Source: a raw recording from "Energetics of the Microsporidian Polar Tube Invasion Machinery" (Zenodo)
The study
The dataset holds live high-speed recordings of spores of the microsporidian Anncaliia algerae in a polar tube firing (germination) assay, in medium with 0, 0.5, 1, 2, 3 or 4% methylcellulose, a thickener that raises viscosity; 0% is the control. The polar tube is the parasite's invasion apparatus.

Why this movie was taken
It is one of many single-spore clips collected across these conditions, here spore 1 at 3%. Single panel, one greyscale transmitted-light channel (exact contrast method uncertain), no fluorescent marker; brightness reflects refraction and focus, not a label. Field 66.5 by 47.1 µm, 0.1524 µm per pixel; 251 frames, 7.59 ms apart (about 132 per second), 0 to 1.90 s. Even spacing is assumed, because some file timestamps lag and then bunch up. Time 0 is only the clip start; the germination trigger, its timing and the temperature are unknown. The authors cropped the clip in space and time around one spore, but which one is not stated; other spores and their tubes may be in view. All frames are kept, with light smoothing and a fixed contrast curve that boosts faint detail. No clock or scale bar is described.

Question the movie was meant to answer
How does polar tube firing proceed, in time and space, in medium of this viscosity?

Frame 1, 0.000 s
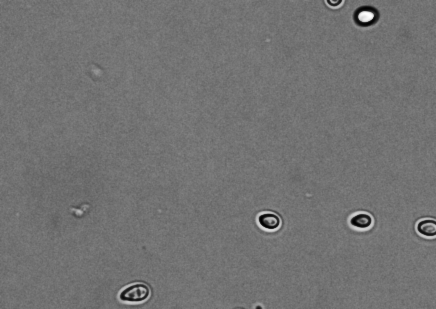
Each oval body is a dormant *Anncaliia algerae* spore, a single parasite cell sealed in a rigid wall of protein and chitin. From other work, the polar tube lies coiled inside, attached at the anterior end by an anchoring disc and wrapped around the infectious sporoplasm, with a vacuole behind. Germination is thought to raise internal pressure, probably through water influx and swelling of the posterior vacuole. The tube then bursts through the thin apical wall, probably turning inside out as it lengthens to many times the spore's length, and becomes the conduit that carries sporoplasm and nuclei into a host. In this species the tube advances at up to about 300 µm/s, and firing plus cargo passage takes about 1.6 s (PMC10468886), so 7.6 ms sampling should resolve it. The 3% methylcellulose raises the drag the tube must overcome, testing how the spore's stored energy drives extension.

No spore has visibly fired yet: the spores, about 3–4.5 µm long, keep closed outlines and no tube projects from any of them. Several taper at one end, but shape alone does not securely identify the firing pole. Their dense, refractile interiors fit packed contents, although the brightest spore and the more mottled, larger one may differ in focus, orientation or internal state. Whether any has already been triggered internally cannot be told.

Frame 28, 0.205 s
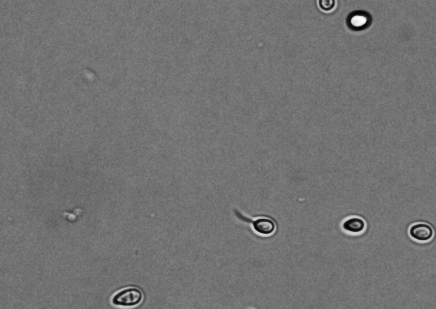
The central spore of the row of three has begun germinating: its polar tube has broken out through the apical wall, which identifies that slightly tapered end as its anterior pole. The spore is still closed at 0.106 s, its apex may be starting to bulge at 0.137 s, and a short stub is clear by 0.167 s. By 0.205 s the visible tube is about 3 µm long and gently curved, so it has gained roughly 2 µm in 38 ms (about 50–60 µm/s in projection). Internal pressure is probably driving new tube out at the tip by eversion, although these frames cannot show the wall turning inside out.

All the spores drift together, but the firing spore lags by a few tenths of a micrometre, away from its tube. This fits recoil against the viscous medium, though a shape change could contribute. Its interior looks rearranged, perhaps as the coils unwind, but tilt could also explain this. The other spores remain closed.

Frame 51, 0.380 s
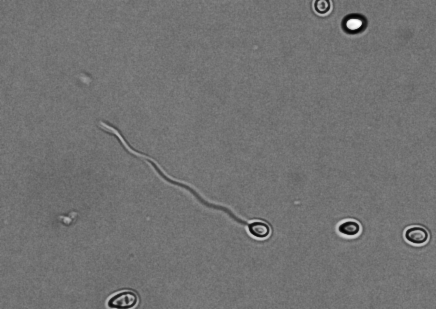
The polar tube is now in its fast extension phase. Its length, from about 3–4 µm at 0.205 s, reaches about 28–30 µm along its path by 0.380 s, many times the spore's length. Extension speeds up from roughly 100 µm/s in the first 60 ms to about 160 µm/s from 0.29 s, and has not slowed by 0.380 s. These are minimum values, because the outer tube's changed contrast suggests it leaves the focal plane.

The bends nearest the spore stay almost in place, flattening slightly, while the tip advances. A tube pushed out from its base would carry those bends forward, so this strengthens the case for eversion at the tip. Such growth would leave most of the formed tube nearly still, so outside drag should rise little with length even in thickened medium. The waviness may be a helix seen in projection.

The firing spore now drifts with its neighbours, so the earlier lag was brief. It has not clearly shrunk, no sporoplasm has emerged, and the other spores remain closed.

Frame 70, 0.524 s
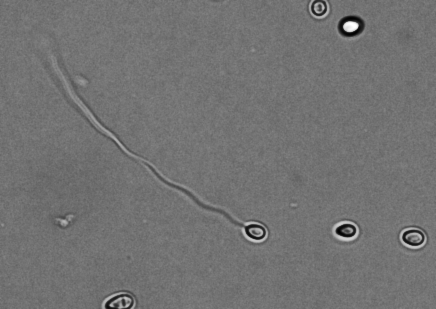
The polar tube is still extending, but its visible advance is slowing. The traceable path grows from about 28–30 µm to at least 40–43 µm, with a faint, defocused continuation beyond. The visible front advances at roughly 150–200 µm/s until about 0.426 s, then about 80–100 µm/s until 0.479 s, and more slowly after that, though its end is hard to place. The outer tube blurs steadily, so it is probably climbing or diving out of focus. Real deceleration, perhaps as driving pressure falls or internal flow resistance rises, cannot be separated from this tilt.

Allowing for the shared drift, the established bends stay where they were laid down and flatten only slightly, while new tube appears beyond the former tip. This again favours eversion at the tip. The newer stretch follows a smoother arc.

The firing spore keeps its outline and a refractile interior, with no clear sign that it has emptied. No sporoplasm is visible outside it, and the other spores remain closed.

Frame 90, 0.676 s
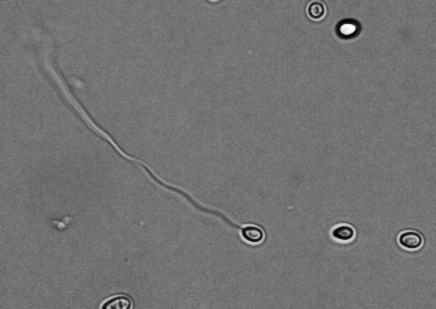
The polar tube has left its fast phase, but its far end is probably still creeping forward out of focus. After shared drift is subtracted, its sharp outer stretch ends about where it did at 0.524 s. The faint continuation beyond gains roughly 2–3 µm (under 20 µm/s on average, most of it early in the interval) and starts to bend over to one side. Slow residual eversion would produce this; swinging of already formed tube could contribute. Microsporidian tubes are generally 50 µm or longer (PMC10468886), so the roughly 40–45 µm traceable here need not be the full length. This slowing therefore cannot be read as a stall caused by viscosity.

The formed tube keeps its waves and simply drifts with the spore and its neighbours, so it is neither being pushed out from its base nor visibly recoiling.

The firing spore also keeps its outline and bright interior structure. Much of its contents may still be inside, although a rigid wall would hold its shape even if material were leaving through the tube. No cargo bulge or released sporoplasm is visible, and the neighbouring spores remain unfired.

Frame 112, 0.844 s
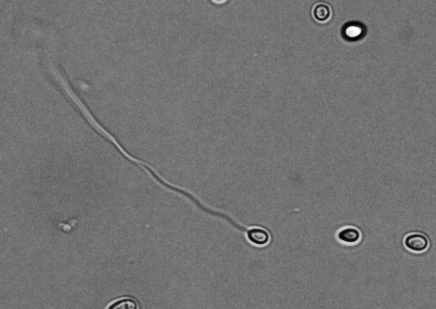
The polar tube shows no measurable lengthening near the spore, so the fast phase of firing is over there, but its far end is still changing shape. After shared drift is subtracted, the sharply imaged stretch ends about 2–4 µm closer to the spore than at 0.676 s. The faint part beyond does not retreat with it: it has turned over into a low arch with a sideways hook, about 1 µm more extended along its curve. The bends nearer the spore keep their spacing and the tube is not being drawn back, so the shortening of the sharp stretch is defocus rather than retraction. Slack tube tilting in the thickened medium or a slowly everting, curving tip could both form the hook, so the end of firing cannot be dated from this view.

The fired spore still has a firm outline and structured interior, with no visible cargo in the tube. Sporoplasm transfer may be hidden, incomplete or yet to begin. The drift shared by all the spores stops and reverses along the row at about 0.74 s. The fired spore and its neighbours turn together, so this is movement of the whole field rather than recoil, and the other spores remain unfired.

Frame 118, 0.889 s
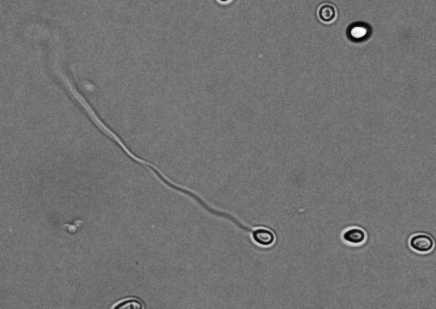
The polar tube's formed part is now essentially static. Once the drift shared by all the spores (about 0.8 µm in 45 ms) is subtracted, its bends keep their spacing and their distance from the apical pole, with no measurable growth or recoil. This fits a tube held in place by viscous drag, with little net force acting along the part in view.

The far, defocused part is less settled. The sharp stretch ends perhaps another 0.5–1 µm closer to the spore, while the haze beyond turns more steeply and then hooks sideways. Because the haze does not retreat with the sharp end, this supports the earlier reading of tilt out of focus rather than retraction. The hook is probably distal tube bending in depth, but a slowly everting tip cannot be excluded.

The fired spore's outline and interior are unchanged, with no visible cargo in the tube or at its end, so sporoplasm transfer remains undetermined. The neighbouring spores remain unfired.

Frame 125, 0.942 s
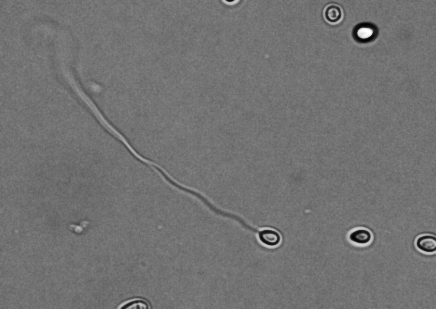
The polar tube's formed part stays at rest. After the shared drift of about 1 µm in 53 ms is subtracted, its bends keep their spacing and their distance from the apical pole, with no measurable growth or recoil. The spore is therefore neither feeding tube out at its base nor drawing it back.

Only the far end is still changing. Its haze has broadened into a clearer arch that rises and then turns sideways, but the arch gets no farther from the spore to within about 0.3 µm. Wider, fainter edges without advance fit distal tube moving deeper out of focus. Slow bending of slack tube in the thickened medium could do this; residual eversion at a hidden, curving tip is not excluded, but it adds no measurable reach here.

The fired spore keeps its outline and refractile interior, and no cargo bulge or released sporoplasm is visible, so transfer remains undetermined. The other spores remain unfired.

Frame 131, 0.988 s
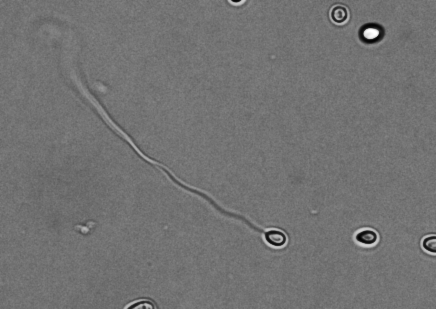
The polar tube and its spore show no measurable mechanical change over these 46 ms. Once the shared drift of about 1 µm is subtracted, the tube's bends, its attachment at the apical pole and the point where it fades out of focus all stay in place to within a few tenths of a micrometre.

The distal arch again gets no farther from the spore. It still rises and hooks sideways, with its end perhaps a little more rounded, but this is too faint to call growth or a released sporoplasm. Any remaining advance in projection is therefore probably below about 20 µm/s, against roughly 160–180 µm/s at the peak. This favours slack distal tube settling in the thickened medium over sustained eversion, although growth along the viewing axis would be missed.

The fired spore keeps its refractile interior and no cargo is visible in the tube, so transfer remains undetermined. The neighbouring spores stay unfired.

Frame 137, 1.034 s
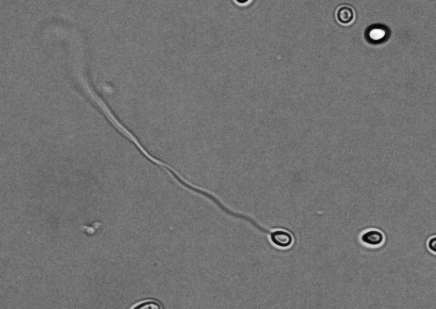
The polar tube and its spore remain mechanically quiet. After the shared drift of about 0.9 µm in 46 ms is subtracted, the tube's bends and its attachment at the apical pole keep their places, so the spore is neither adding tube at its base nor drawing it in.

The far tube may still be settling slightly. Its double-edged, blurring stretch begins perhaps a few tenths of a micrometre closer to the spore and meets the haze at a steeper angle, while the distal arch keeps its height and sideways hook. Because the arch does not retreat, this fits continued slow tilting out of focus rather than retraction, but the change is near the limit of measurement. The absence of further outward shift in the arch again argues against sustained eversion in projection.

No bulge travels along the tube and the spore's interior stays refractile, so sporoplasm transfer remains undetermined. The neighbours stay unfired.

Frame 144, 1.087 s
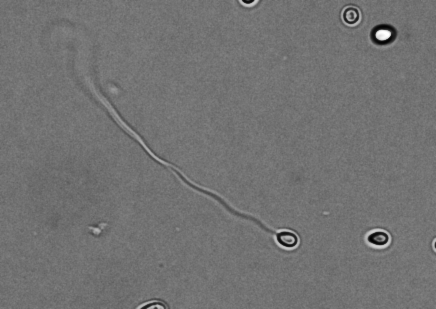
The polar tube and its spore stay mechanically at rest. Once the shared drift of about 0.9–1 µm in 53 ms is subtracted, the bends and the attachment at the apical pole hold their places. The empty-looking medium around the unfired spores shows only the same drift.

The far tube is still slowly defocusing. The edges of its steep, double-edged stretch lie slightly farther apart and are fainter, and the arch beyond looks broader, while its top stays at about the same distance from the spore. Broadening on both sides without a net advance fits distal tube moving deeper out of focus better than a tip still everting in this plane, though growth along the viewing axis would be missed. The thickened medium probably slows this settling, but one spore without a control cannot show that.

No bulge moves along the tube and the spore keeps its refractile interior, so sporoplasm transfer remains undetermined.

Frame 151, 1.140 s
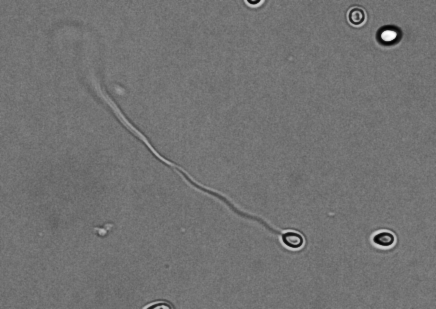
The polar tube and its spore remain at rest, so any pressure left in the spore is producing no measurable movement in this plane. After the shared drift of about 0.9 µm in 53 ms is subtracted, the bends and the apical attachment hold their places. The unfired neighbour in the row moves by the same amount, so the fired spore is neither recoiling from its tube nor being pulled along it.

The distal tube continues to fade: the two edges of its steep stretch and the arch beyond are fainter, but the top of the arch does not advance. This fits slow settling out of focus, although hidden growth in depth remains possible.

The fired spore's interior looks paler than that of its unfired neighbour, but differences in tilt or focus could explain this, so it does not show emptying. No bulge travels along the tube, and sporoplasm transfer remains undetermined.

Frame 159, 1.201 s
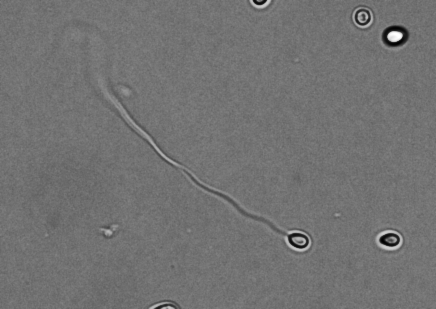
The polar tube and its spore remain mechanically at rest. Fired and unfired spores all drift about 0.9 µm in 61 ms. Once that is subtracted, the tube's bends and its attachment at the apical pole hold their places, so the spore is neither adding tube at its base nor pulling it back.

The distal tube continues its slow fade. Its steep, double-edged stretch is fainter and may have shifted sideways by a few tenths of a micrometre, while the arch beyond it travels with the drift and does not advance. This again fits slack tube settling in depth rather than eversion in this plane. A small particle beside this stretch also looks more blurred, so local movement of the medium may contribute, although the particle could be moving in depth by itself.

The fired spore keeps its outline and structured interior. No bulge moves along the tube, so sporoplasm transfer remains undetermined, and the neighbouring spores stay unfired.

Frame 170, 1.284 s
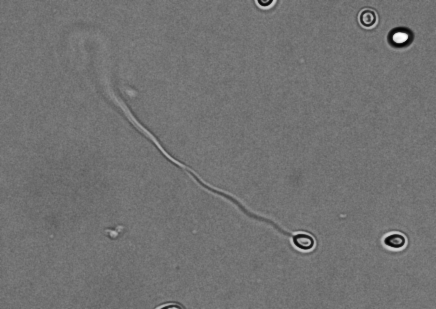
The polar tube and its spore remain mechanically at rest, and the medium carrying them is slowing. Fired and unfired spores all drift about 0.8 µm in 83 ms (about 10 µm/s, against about 15 µm/s over the previous interval). Because they slow together, this reflects bulk flow rather than force from the fired spore. With drift removed, the tube's bends and its apical attachment hold their places to within a few tenths of a micrometre, so there is no measurable feeding or withdrawal at the base.

The distal tube is still rearranging faintly. Its arch looks more tightly hooked, with the top perhaps half a micrometre closer to the firing axis but no farther from the spore. Slack tube curling or tilting in depth could produce this, though hidden eversion remains possible. The particle beside it looks crisper again, so its earlier blur was probably its own tumbling and weakens the suggestion of local medium movement.

No bulge is visible in the tube, so sporoplasm transfer remains undetermined. The other spores stay unfired.

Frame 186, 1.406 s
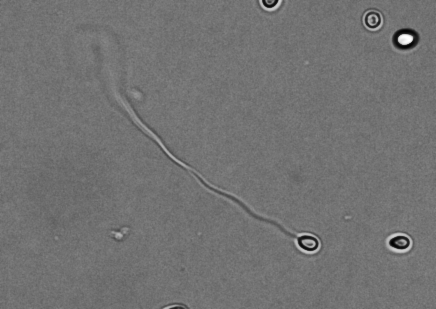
The polar tube remains mechanically quiet near the spore, while its distal end now turns back on itself. Fired and unfired spores all drift about 0.8 µm in 122 ms, a shared drift that has settled at about 6 µm/s from the earlier 10 µm/s. With that drift removed, the tube's bends and apical attachment hold their places to within a few tenths of a micrometre. The spore is neither feeding tube out nor drawing it back.

Farther out, a faint limb appears beyond the top of the arch and runs back toward the spore for roughly 2–3 µm, while the top itself gets no farther away. The steep, blurred stretch swings toward the small particle by about 0.3–0.5 µm. Slack tube bending or tilting in depth could reveal the limb, but slow eversion along a curved path would also build it. The stationary arch top no longer argues against eversion, because a recurved tip can lengthen without advancing outward. In other work, extruded *A. algerae* tubes can end in a J-shaped hook (PMC10468886).

No bulge travels along the tube and the fired spore's interior is unchanged, so sporoplasm transfer remains undetermined. The other spores stay unfired.

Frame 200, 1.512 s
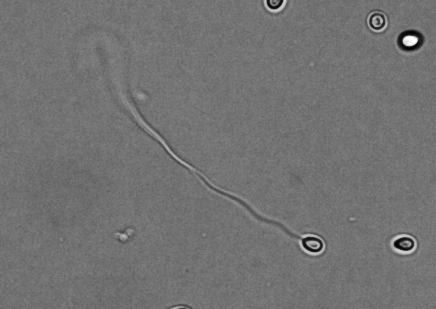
The far end of the polar tube is still changing shape, while the part near the spore stays mechanically quiet. Fired and unfired spores all drift about 0.7–0.8 µm in 106 ms (about 7 µm/s), so the bulk flow is steady. With drift removed, the bends and apical attachment hold their places, with no feeding or withdrawal at the base.

The distal arch has become a rounder hook. Its top still gets no farther from the spore, but the limb that turns back toward the spore, already faintly present at 1.406 s, becomes clearer and reaches perhaps 0.5–1 µm farther round. Its end now looks like a compact patch rather than a fading haze. Slow eversion around the curve, at 10 µm/s or less, would produce this, as would slack tube curling or tilting toward focus. The compact end could be a tube tip seen nearly end-on, or the first material gathering there; it is too faint to choose.

No cargo bulge or released sporoplasm can be identified, and the neighbours remain unfired.

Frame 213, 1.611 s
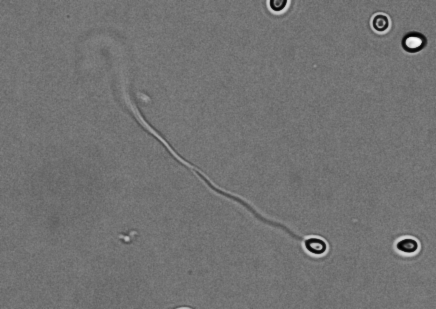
The polar tube remains at rest near the spore, with no sign that its recurved far end is still growing. Fired and unfired spores all drift about 0.5–0.6 µm in 99 ms (roughly 6 µm/s). With that removed, the tube's bends keep their spacing and its apical attachment holds, so there is no measurable feeding or withdrawal at the base.

Farther out, the steep stretch stands more upright, by nearly half a micrometre. The arch and its returning limb keep their contrast and the limb's compact end stays where it was, so the hook has stopped lengthening in projection. This weakens the case for continuing eversion around the curve, though growth in depth would still be missed. Late in the interval, halos and interiors change in several spores at once, indicating a shared focal shift. The tube near the spore keeps its contrast through it, so the shift is small for the tube.

The fired spore's more compact bright interior has the same probable cause and does not show emptying. Sporoplasm transfer remains undetermined, and the neighbours stay unfired.

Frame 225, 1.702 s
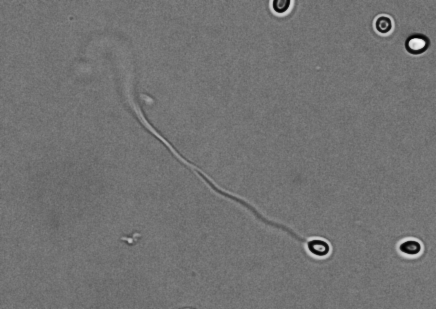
The far end of the polar tube becomes active again, which may be the first hint of cargo arriving there. The compact patch at the end of the returning limb changes in the last frame of the interval: a darker rim forms around it and its centre shifts about 0.6 µm away from the steep stretch, although all the spores drift the opposite way. A shared focal shift alone would not explain this sudden local movement. In other work, sporoplasm emerges as a rounded droplet at the tube tip, so this could be its release. A late stretch of everting tube or a defocused curl could look similar. The 1.611 s case against continued distal activity is therefore weaker.

Nearer the spore, the bends and apical attachment hold their places. The fired spore's interior shows no clear emptying, and no bulge is visible in the tube. Fired and unfired spores drift about 0.5 µm in 91 ms (roughly 6 µm/s), the same slow flow as before. The neighbours remain unfired.

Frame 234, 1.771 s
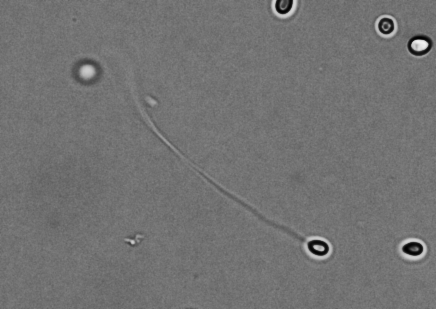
The parasite now delivers its cargo: a rounded droplet, almost certainly sporoplasm, is distinct at the tube's far end by 1.710 s, about 1.57 s after the tube broke out. This makes the late eversion or defocused curl considered at 1.702 s unlikely. The droplet's contrast triples by 1.771 s while its half-maximum width grows only from about 1.6 to 1.8 µm, so it is probably filling.

As the droplet strengthens, the tube loses about 40% of its wave height near the spore and about a third of its contrast. The unfired spores' contrast changes only slightly and gradually, so defocus does not explain this; cargo leaving the lumen probably does. In other microsporidia too, the tube shortens after cargo emergence (PMC10931468). Here the unfired spores drift about 0.4 µm, whereas the fired spore slows and from about 1.74 s moves roughly 0.1 µm backward against the drift, toward its tube. The droplet shifts about 0.2 µm toward the spore relative to the drift. Spore attachment to the chamber surface could stop the spore but not reverse it, so a contracting tube pulling on both ends is the likelier cause.

The fired spore's interior looks more uniform, but this does not prove emptying, and cargo passage through the tube was not directly seen.

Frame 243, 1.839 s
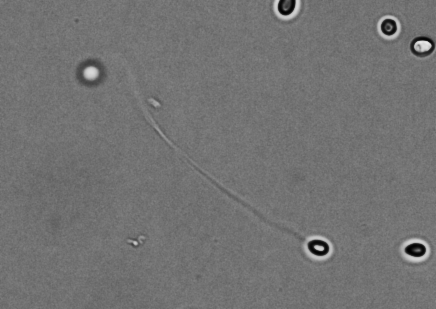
The polar tube is still shortening as sporoplasm release ends, drawing the empty or emptying spore toward the droplet. The unfired spores and nearby particles drift about 0.4–0.5 µm in 68 ms, while the fired spore first continues slightly backward and then, after about 1.80 s, moves forward more slowly than they do. The droplet moves with the drift and about 0.15 µm more, so the straight-line distance from spore to droplet falls by about 0.5 µm, to roughly 43.7 µm. The tube is smooth near the spore, which fits contraction having taken up its waves, although slow tilting or, in the later part, contact between the spore and the chamber surface could contribute.

The droplet stays round. Its contrast and half-maximum width (about 1.8 µm) level off by about 1.79 s, and the tube's loss of contrast levels off by about 1.82 s, so visible delivery took roughly 80–110 ms. The two plateaus together suggest that the lumen has given up most of its refractile contents. The link between tube and droplet is unresolved, and the neighbours remain unfired.

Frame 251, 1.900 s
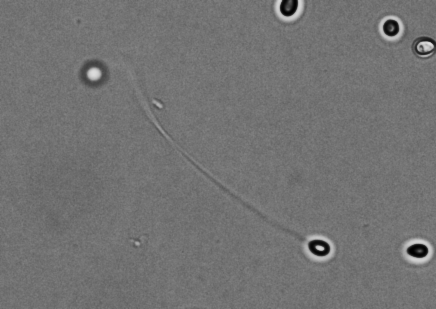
The spent polar tube is probably still shortening or straightening, though more weakly, as the clip ends with the sporoplasm outside. Over 61 ms the unfired spores drift about 0.3–0.4 µm and the fired spore only about 0.15 µm, while the droplet moves about 0.45–0.5 µm. The spore-to-droplet distance therefore falls smoothly by another 0.3–0.4 µm, to about 43.3 µm. The tube near the spore stays almost straight, which fits a tube drawn taut, but the spore touching the chamber surface could also hold it back.

The sporoplasm droplet stays round, with a half-maximum width of about 1.7 µm, so it is neither visibly growing nor bursting. The unfired spores' contrast changes strongly here, indicating a larger focal shift, yet the tube's and droplet's contrast barely changes. The tube's earlier fading is therefore not simply the same focal effect. The faint tube end cannot be traced to the droplet, so their attachment remains unresolved.

In this spore, rapid visible extension and the droplet's appearance are separated by more than a second; this one clip cannot attribute the delay to viscosity. No other spore visibly fires.

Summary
A microsporidian spore stores a coiled polar tube and uses internal pressure to fire it as a conduit for its infectious sporoplasm. One *Anncaliia algerae* spore did this here. Its tube broke through the anterior wall at about 0.14 s, recoiling the spore about 0.3 µm, then accelerated from about 60 to 160–180 µm/s. The tube reached about 28–30 µm by 0.380 s and at least 40–43 µm by 0.524 s, before its outer part left focus. Its bends stayed where they formed, which favours eversion at the tip over pushing from the base.

From about 0.52 to 1.5 s the tube near the spore was quiet, while its defocused end crept a few micrometres, arched over and turned back into a hook. A rounded droplet, almost certainly sporoplasm, appeared there at 1.70–1.71 s and filled within about 80 ms. Over nearly the same time the tube lost its waves and about half its contrast, and the spore moved toward it, probably as the tube emptied and shortened. The spore wall kept its shape. Cargo passage was not directly seen, and no other spore visibly fired.

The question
The movie answers the question partly. For one spore in 3% methylcellulose, firing has distinct stages: breakout (0.137–0.205 s), fast extension (to about 0.43 s), slowing (to about 0.52 s), slow distal change with the near tube quiet (to about 1.70 s), then droplet filling and tautening (from 1.702 s). Breakout to droplet takes about 1.57 s, close to the 1.6 s reported for the whole process in this species (PMC10468886). In two other clips it takes about 1.4 s (another 3% spore) and 1.1 s (a 2% spore).

Full length and the end of eversion remain unknown because the distal tube leaves focus. A focal shift from about 1.57 s does not explain the droplet or the tube's fading, which are sudden and local. The trigger time is unknown, and single spores vary too much to attribute any stage to drag.

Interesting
1. The droplet appears more than a second after fast extension ends. A static phase before cargo emergence is known, but here the distal end still creeps and hooks. Cargo may move slowly, the tip may stay closed, or hidden eversion may continue. Labelled nuclei or cytoplasm, imaged in fast 3D at each viscosity, would separate these.

2. The tube straightens and fades as the droplet fills. The gap between fired and neighbouring spores, 13.9–14.0 µm from 0.844 to 1.702 s, is about 15.1 µm at 1.900 s. For about 50 ms from 1.74 s the spore moves nearly 0.2 µm against the drift, which surface contact alone could not cause. The tube probably contracts as contents leave; another 3% spore and a 2% spore also straighten as their droplets appear. I am fairly confident, although tilt could add to the straightening. Marks on the tube, tracked in 3D, would test this.

3. The bends stay fixed during extension, so most formed tube may slide little against the medium and drag may concentrate near the tip. I am fairly confident of the stationary bends, less so of the drag. Beads attached to the tube and flow tracers would test it.

